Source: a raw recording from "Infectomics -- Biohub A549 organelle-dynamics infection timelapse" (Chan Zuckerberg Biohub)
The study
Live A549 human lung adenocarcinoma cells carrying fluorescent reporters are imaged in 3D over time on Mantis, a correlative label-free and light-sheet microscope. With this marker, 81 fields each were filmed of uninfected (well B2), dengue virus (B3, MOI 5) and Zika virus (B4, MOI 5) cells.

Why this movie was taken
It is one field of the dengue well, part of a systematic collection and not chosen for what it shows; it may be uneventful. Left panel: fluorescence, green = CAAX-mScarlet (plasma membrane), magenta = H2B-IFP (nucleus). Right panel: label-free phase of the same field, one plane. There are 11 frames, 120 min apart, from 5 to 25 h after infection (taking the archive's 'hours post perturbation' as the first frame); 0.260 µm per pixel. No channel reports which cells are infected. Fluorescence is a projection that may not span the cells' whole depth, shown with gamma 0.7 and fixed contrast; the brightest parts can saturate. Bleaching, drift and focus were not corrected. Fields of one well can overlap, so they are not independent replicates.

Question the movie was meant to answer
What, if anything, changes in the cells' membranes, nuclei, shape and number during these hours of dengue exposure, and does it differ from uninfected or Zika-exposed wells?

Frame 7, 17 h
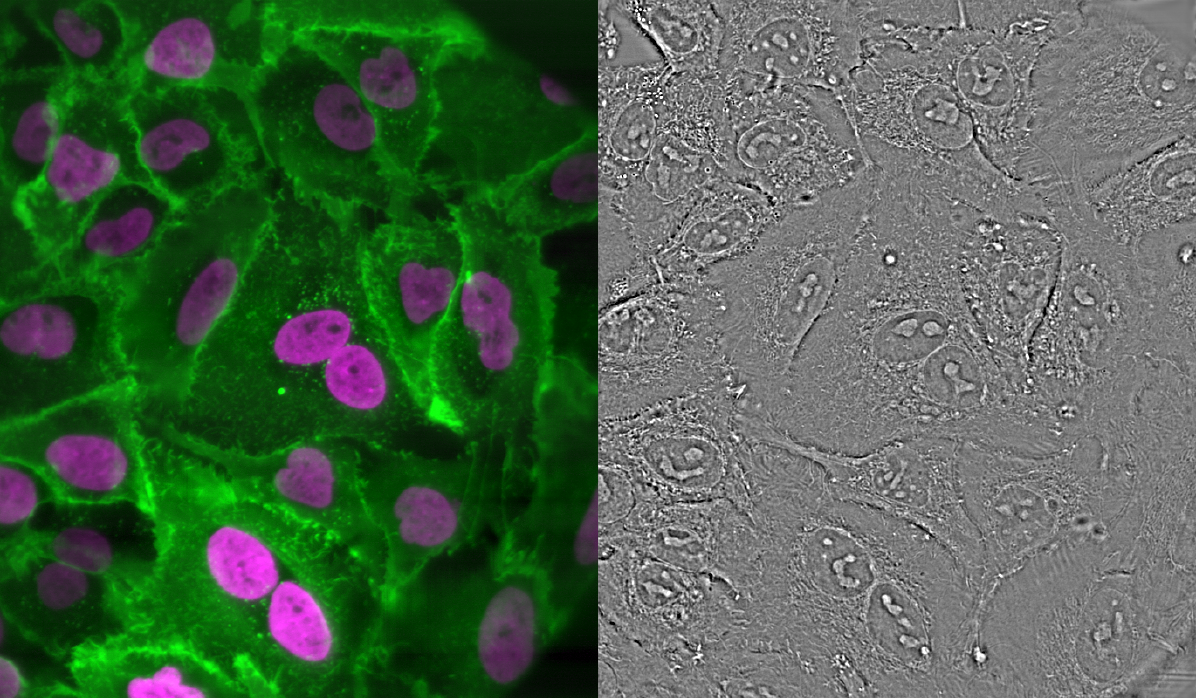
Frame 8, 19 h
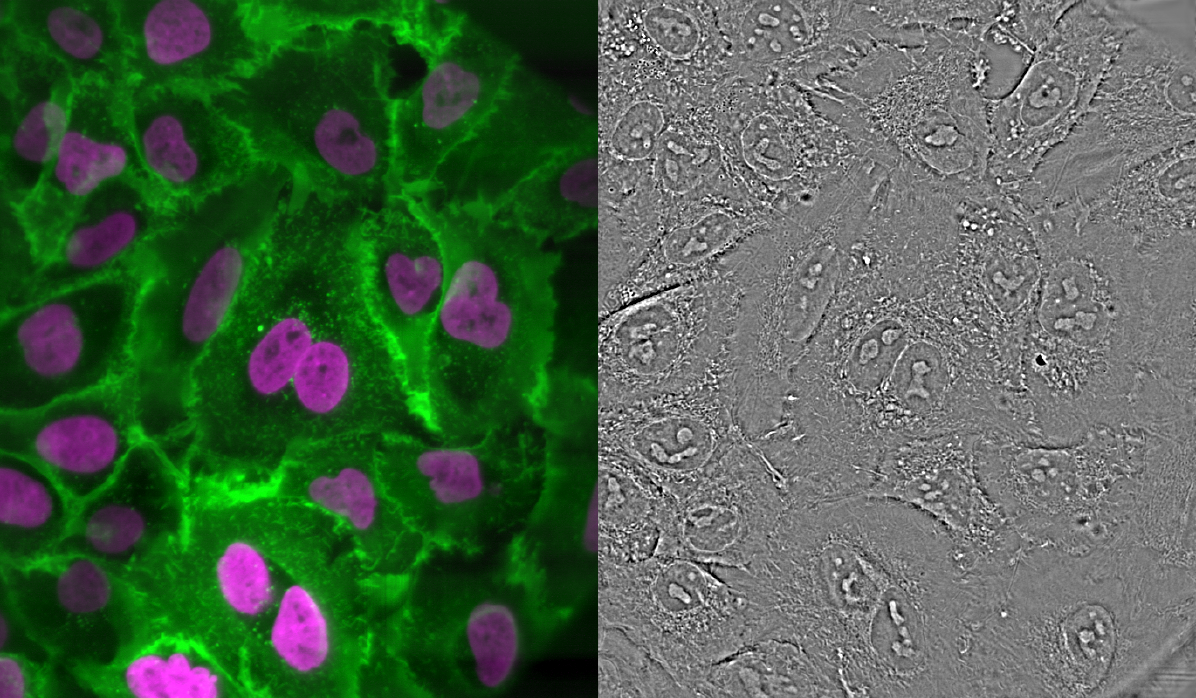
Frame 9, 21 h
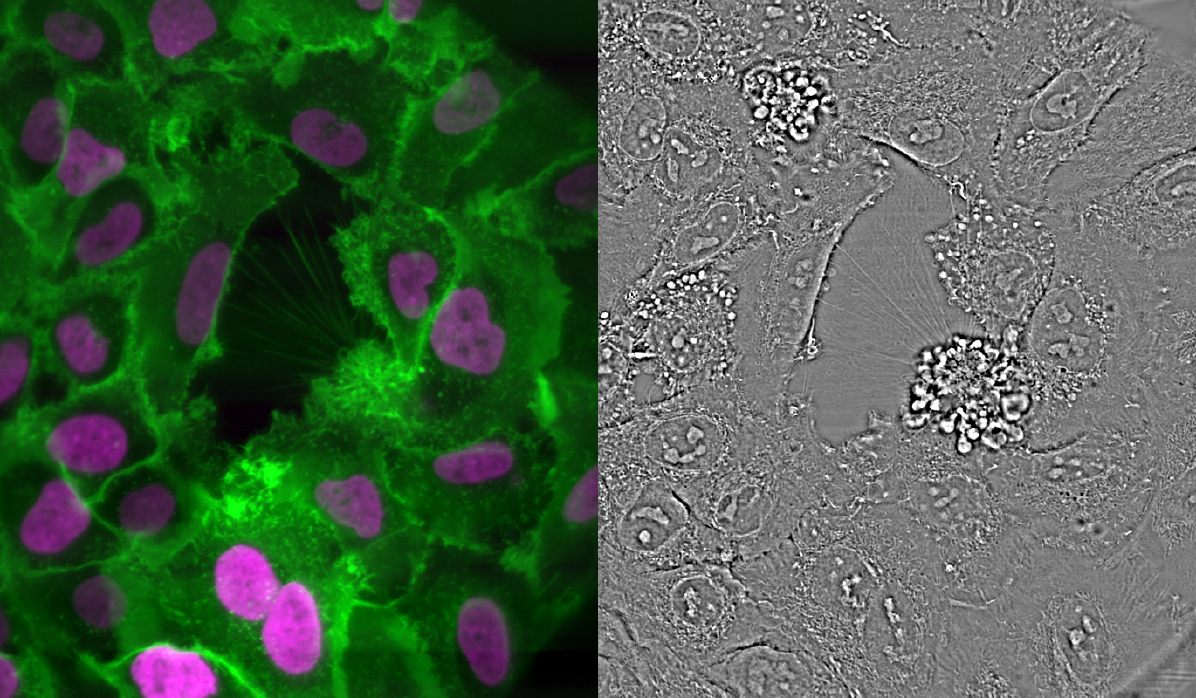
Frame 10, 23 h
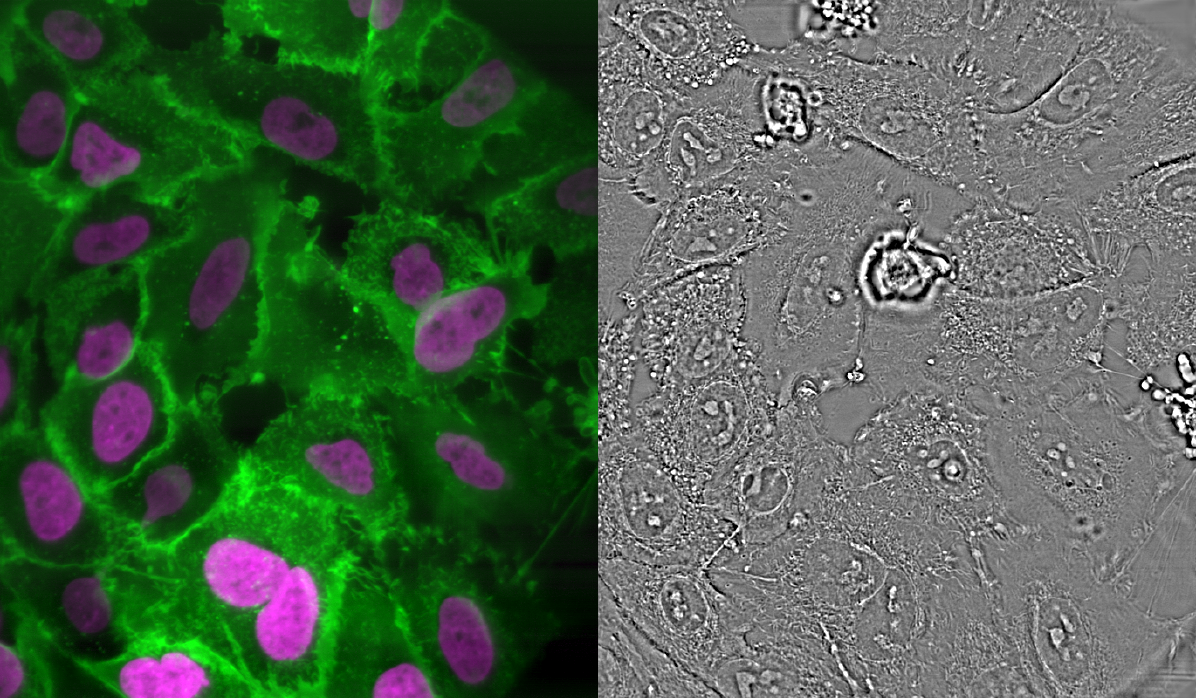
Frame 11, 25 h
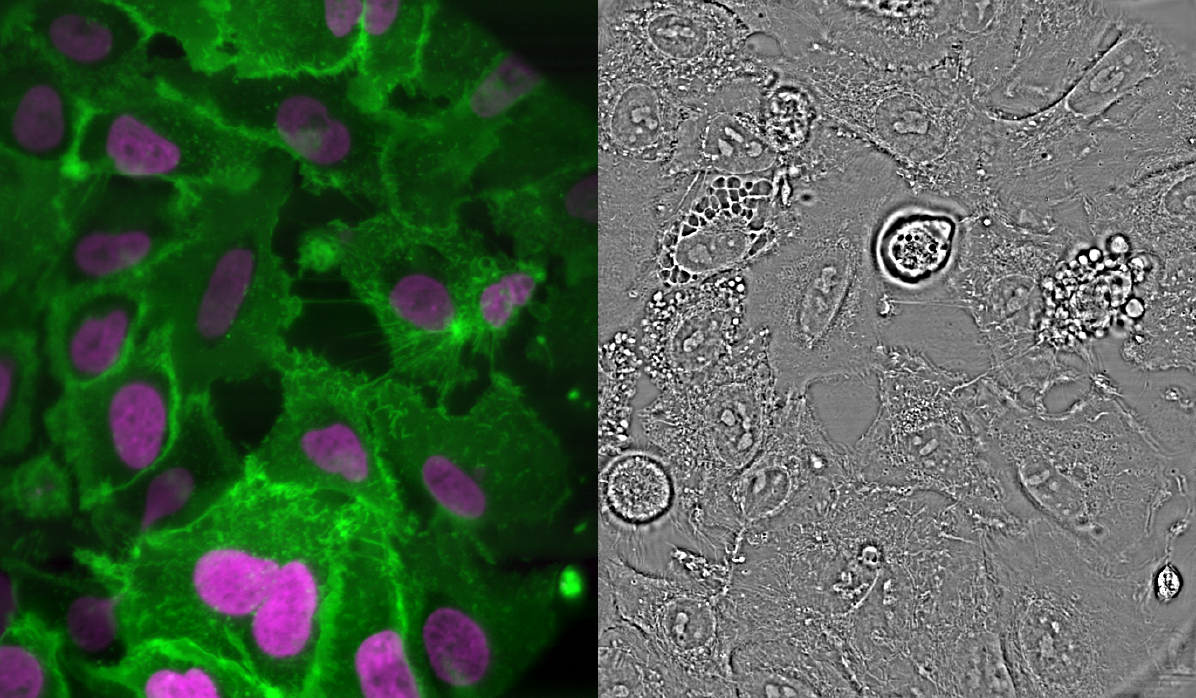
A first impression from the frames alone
A cell fills with a honeycomb of large vacuoles within two hours while its nucleus stays intact. Phase shows packed, sharply bounded vacuoles at 25 h that were absent at 23 h. The cell stays flat and attached, unlike the blebbing cells nearby, so this may be a second response or death route (paraptosis-like ER swelling, swollen endosomes or macropinocytosis). ER-derived vacuoles are reported for the related Zika virus, but infection of this cell is not shown. The vacuoles have no conspicuous bright CAAX rims in the projection. That weakly disfavours plasma-membrane-derived macropinosomes, although the projection could hide rims.

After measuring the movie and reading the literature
Dengue-exposed cell suddenly fills with fluid vacuoles
In a dengue-exposed well, one attached lung cell went from ordinary cytoplasm to a foam of micrometre-sized pockets between two frames two hours apart while its nucleus stayed whole, and a second cell in a separate field of that well had similar, smaller pockets at the same time.

What cannot be tested here comes first: no organelle, virus or death marker was recorded, the movie ends at 25 h, and only six of 243 fields were seen.

One attached A549 cell, among 16 segmented nuclear objects in the last frame, has ordinary cytoplasm at 19-23 h and is packed with dark compartments at 25 h. Their bright walls press into polygons; the dark cores are about 2 µm across in a mask that is not clean. Local phase contrast rises from 44 to 68 while whole-field contrast and sharpness hardly change. Phase shows a single plane, and its filtering may sharpen walls, so vacuoles outside that plane at 23 h could have been missed. The nucleus and nearby filaments were in focus then, which makes this unlikely. The two-hour onset is thus good evidence in one cell, not certain.

The nucleus is whole and its H2B does not brighten, but its area falls from 153 to 125 µm2 and its outline is the most concave of five frames. It is unfragmented, not unchanged.

The pockets are not ordinary blebs: blebs are bright with dark surrounds, and these are the reverse. A lobed nucleus makes a similar pattern in an uninfected cell, but here the pockets lie outside the H2B nucleus.

A second cell, cut by the edge of dengue field 005000, shows smaller, rounder pockets beside a whole nucleus at 25 h. Its detector score, 7, equals that of a false positive, so it rests on inspection. By non-overlapping field the tally is dengue 2 of 2, uninfected 0 of 2, Zika 0 of 1. With one well each and a main field picked for the event, this is a lead. Late culture stress is an equal rival.

The first reader's argument from missing CAAX rims fails. Correlation at the walls is weakly positive, similar to that in known blebs, and absent in the second cell; the projection could also hide rims. Swollen endosomes or macropinosomes remain nearly as likely as ER or mitochondria.

No paper accompanies the record. ER-derived vacuolation is described for Zika, and dengue is linked to vacuolated monocytes and glioblastoma cells. Nine searches found no live record of onset in dengue-exposed A549 cells. I call it a new case of a known kind. Blind counts in all 243 fields and the existing 3D stacks would test the link to dengue and the membrane origin.

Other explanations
(1) Swollen endosomes/lysosomes or macropinosomes: fits the form equally; CAAX gives no contrary evidence and a faint hint in favour. About 35%. (2) Acute osmotic or ionic failure just before lysis: speed and nuclear shrinkage fit; no later frame to test. About 15%. (3) Infection-independent late stress (medium, light dose, crowding), a rival on cause: both cases are in the last frame; two uninfected fields at 25 h show none, too few to exclude it. About 50%. (4) Ordinary blebs from above: blebs and granules nearby are bright with dark surrounds, opposite in sign. About 5%. (5) Focus or plane: phase is one plane, so vacuoles present at 23 h outside it could have been missed; the nucleus, nucleoli and perinuclear filaments were in focus at 23 h, which makes this unlikely for the honeycomb itself (about 5%) but leaves the onset time less secure (about 10-15%). (6) Lobed nucleus, which does look like honeycomb in an uninfected field (other7 frame 3): unlikely here, as the compartments lie outside the H2B nucleus (a check picture; mean H2B in the impure mask 16.9 against 71 in the nucleus).

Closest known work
Nearest opened: PMC6971992 (passages), review citing Monel et al. 2017 (EMBO J; not found or opened): time-lapse and electron microscopy of extensive ER-derived vacuoles and paraptosis-like death in Zika-infected cells. Same: extensive vacuoles, live imaging. Differs: Zika, organelle identified, death followed.
PMC10476378 (opened, passages): dengue 3 in U251 glioblastoma cells, TEM shows vacuolised cells and enlarged ER, read as apoptosis. Same virus species; fixed cells, other cell line.
PMC8121593 (opened, passages): dengue vacuolation of blood monocytes at 24 h, 82.5% v 24.1% mock; phagocytes, TNF-linked.
PMC7508361 (opened, passages): Zika in myoblasts, caspase-independent vacuolation at 48 h.
PMC9555206 (opened, passages): Zika vacuoles in neural progenitors.
PMC3366941 and PMC6385239: openings only, not opened.
Left as new: only the live view of onset between two frames in a dengue-exposed A549 cell.

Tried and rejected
The first lumen detector counted blebs and edges; its edge hit in other3 led to the second cell. The stricter one still returned blebs, ruffles and a lobed nucleus, so hits were checked by eye, not blind. CAAX rim correlation barely detected known blebs and was dropped as evidence either way. Dark-ringed dots in the same corner (frames 3-8) and small dark vacuoles in other2 frames 10-11 were considered as precursors; continuity could not be shown. Not opened: dengue fields 000008 and 005008, uninfected 003002 (five-movie limit).

